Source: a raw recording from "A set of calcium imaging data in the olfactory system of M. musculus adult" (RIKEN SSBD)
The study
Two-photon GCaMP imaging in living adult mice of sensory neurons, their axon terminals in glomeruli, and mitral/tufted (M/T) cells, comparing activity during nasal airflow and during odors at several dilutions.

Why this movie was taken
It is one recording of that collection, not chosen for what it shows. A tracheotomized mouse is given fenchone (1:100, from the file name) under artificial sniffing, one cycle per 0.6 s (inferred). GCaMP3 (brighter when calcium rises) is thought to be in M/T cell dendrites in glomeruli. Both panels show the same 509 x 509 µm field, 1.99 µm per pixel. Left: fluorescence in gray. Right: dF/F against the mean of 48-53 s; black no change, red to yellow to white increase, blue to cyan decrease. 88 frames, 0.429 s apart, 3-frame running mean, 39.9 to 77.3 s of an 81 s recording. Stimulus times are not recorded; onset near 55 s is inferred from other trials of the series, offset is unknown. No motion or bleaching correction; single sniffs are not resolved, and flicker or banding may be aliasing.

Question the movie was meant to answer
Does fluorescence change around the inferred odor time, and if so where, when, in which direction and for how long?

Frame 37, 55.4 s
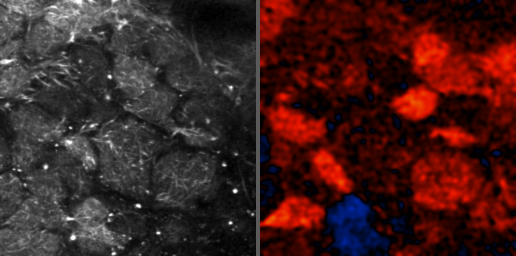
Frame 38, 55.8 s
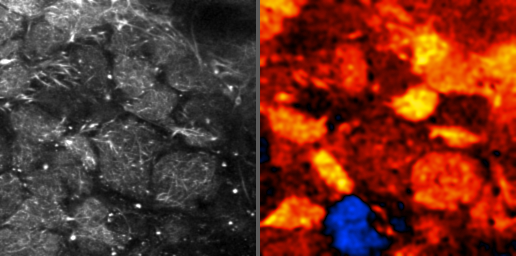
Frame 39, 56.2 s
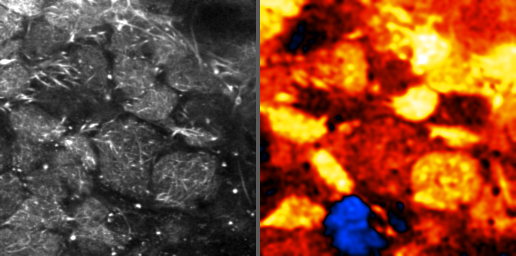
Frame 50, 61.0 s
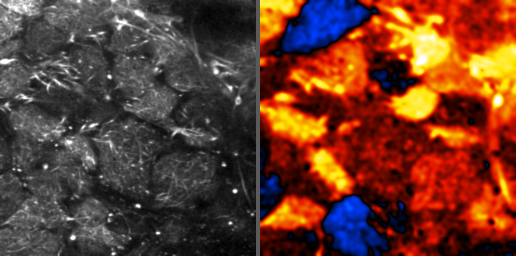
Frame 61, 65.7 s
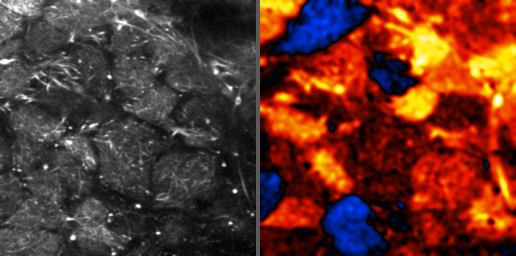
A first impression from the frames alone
Suppression has three time courses in one field. Seen: the bright lower glomerulus is below baseline at 55.4 s, with the first excitation. The one beyond the late joiner has a small dip at 56.2 s and a full bordered decrease by 58.0 s. The one above the central glomerulus passes from a weak rise to patches below baseline near 61 s and to a near-continuous decrease by about 65 s. Relief is staggered too: 67.8-68.3 s, about 68.7 s and about 69.1 s, so the first suppressed recovers first. Inference: a single shared inhibitory signal would not easily produce this. Fast loss of airflow-driven input, feedforward inhibition and slowly building or presynaptic inhibition could each dominate in a different glomerulus.

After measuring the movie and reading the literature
Odor dims two smell glomeruli at different speeds
In three of three repeats on one patch of one mouse's olfactory bulb, fenchone dims one glomerulus almost at once and another roughly one to two seconds later, while the reported third, slowest one is mainly a response that fades.

What could not be tested comes first. There is no glutamate signal, drug, second odor or second animal here, and axial motion was not measured. The result concerns timing in two glomeruli of one field, in 3 of 3 trials; its cause is open.

A glomerulus is where one receptor type hands its signal to mitral/tufted dendrites. Most glomeruli here brighten with fenchone. The lower one instead dims with the first excitation, half-complete at 55.3-55.4 s. The top one first brightens slightly and reaches half its dimming at 57.8-58.0 s.

Two features of the recording stretch this lag. Scattered light from bright neighbors fills the dark gaps; subtracting it once cuts the lag from about 2.5 to 1.04-1.66 s. The image also seems to be scanned from top to bottom: excited pixels low in the field start 0.26-0.36 s earlier, so the lower glomerulus is read later in each frame and looks early by perhaps 0.2-0.34 s. The running mean blurs onsets but blurs both alike. Together they leave about 0.7-1.4 s. Only extreme oversubtraction makes the lag unresolved. Fine dendritic texture, which a smooth halo hardly alters, lags by 1.8-2.2 s, with bootstrap lower bounds of 1.1-1.3 s in the three trials. Processing and display therefore exaggerate the lag but probably do not create it.

The third glomerulus does not fit the claim. It brightens by 36-40%, fades, and passes the threshold below baseline before odor end in 0 of 3 trials. Its texture does turn negative during odor, at scattered times, so some hidden suppression is possible. Its trace resembles the adapting central glomerulus.

Relief is less clear than reported. By mean brightness the lower glomerulus recovers first in 3 of 3 trials, but texture gives a tie in the main movie, and the other two are not separable.

A ripple at the sniff alias weakens late in odor in both suppressed glomeruli, in 3 of 3 trials, and returns. This suggests that sniff-driven activity is lost, by inhibited sensory input or by interglomerular inhibition; which one is inference. Shared suppression opposed by excitation that decays differently in each glomerulus remains possible. Nothing identifies feedforward, GABA-B or dopamine inhibition.

The nearest paper that I opened, PMC8059884, already shows suppressed and temporally varied glomeruli, with suppression usually accompanied by reduced glutamate. What is left is the reproducible lag between two suppressed neighbors in one field. The dataset's own paper was unavailable, so it may already plot this.

Verdict: two suppression time courses are supported; three, and three mechanisms, are not.

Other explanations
1. One fast suppression, delays only halo and scan timing. For: together they can remove about half or more of the raw 2.5 s lag; at gap x3 plus raster it is unresolved. Against: texture bootstrap, no resample at or below 0.43 s in 3/3; low+gap fits top badly (R2 0.12/0.07/0.21). 13%.
2. Shared suppression opposed by glomerulus-specific decaying excitation. For: top texture rises +8% in the main movie, but only -2 and +3% in the others. Against: low plus central excitation fits top poorly (R2 0.22/0.25/0.37), though own excitation was not measurable. 35%, compatible with different net time courses.
3. Three different inhibitory mechanisms (the reader's). Against: mid below threshold before odor end in 0/3; mechanisms unmeasured. 7%.
4. Slow presynaptic GABA-B or dopamine action. Against: suppression persisted after GABA-B block in PMC8578712, other odors. 10%.
5. Motion, focus, bleaching. Against: small lateral shift, recovery, 3/3 repeats; axial motion not tested. Under 3%.
Rivals 2 and 4 overlap with the main account.

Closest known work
Nearest, PMC8059884 (opened, passages): glutamate and calcium in M/T tufts. Same: suppressed glomeruli, varied slow dynamics, suppression usually with reduced glutamate. Differs: 2-4 s odors, and no onset or relief comparison between suppressed glomeruli in the passages read. Left as new: only the reproducible low-top lag in one field.
PMC8578712 (opened): MT suppression persists after GABA-B block.
PMC6597857 (opened): suppression at single-inhalation scale, some in OSN inputs.
PMC11908152 (opened): M/T glomeruli suppressed or excited by concentration.
PMC4219419 (opened): slow and adapting M/T dynamics in 15 s odors.
PMC3610170, PMC7335155, PMC7073388 (opened): background. Only passages were read in all of these.

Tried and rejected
Halo as the whole cause: gap multiplier swept 0-3 over four masks, lag shrinks but never vanishes. Single shared trace with gap light and central excitation: top R2 up to 0.39. Halo gradient in top: rim half 58.3-58.7 s, deeper 57.8-58.1 s, so the rim is delayed but the core is not fast. Color decoding gave about 0.6-0.67 of gray dF/F; timings agree, amplitudes are uncertain. Texture under-reads the mean in the round excited glomerulus, so it is used for timing and sign. A search for OSN inhibition was refused as over the limit.

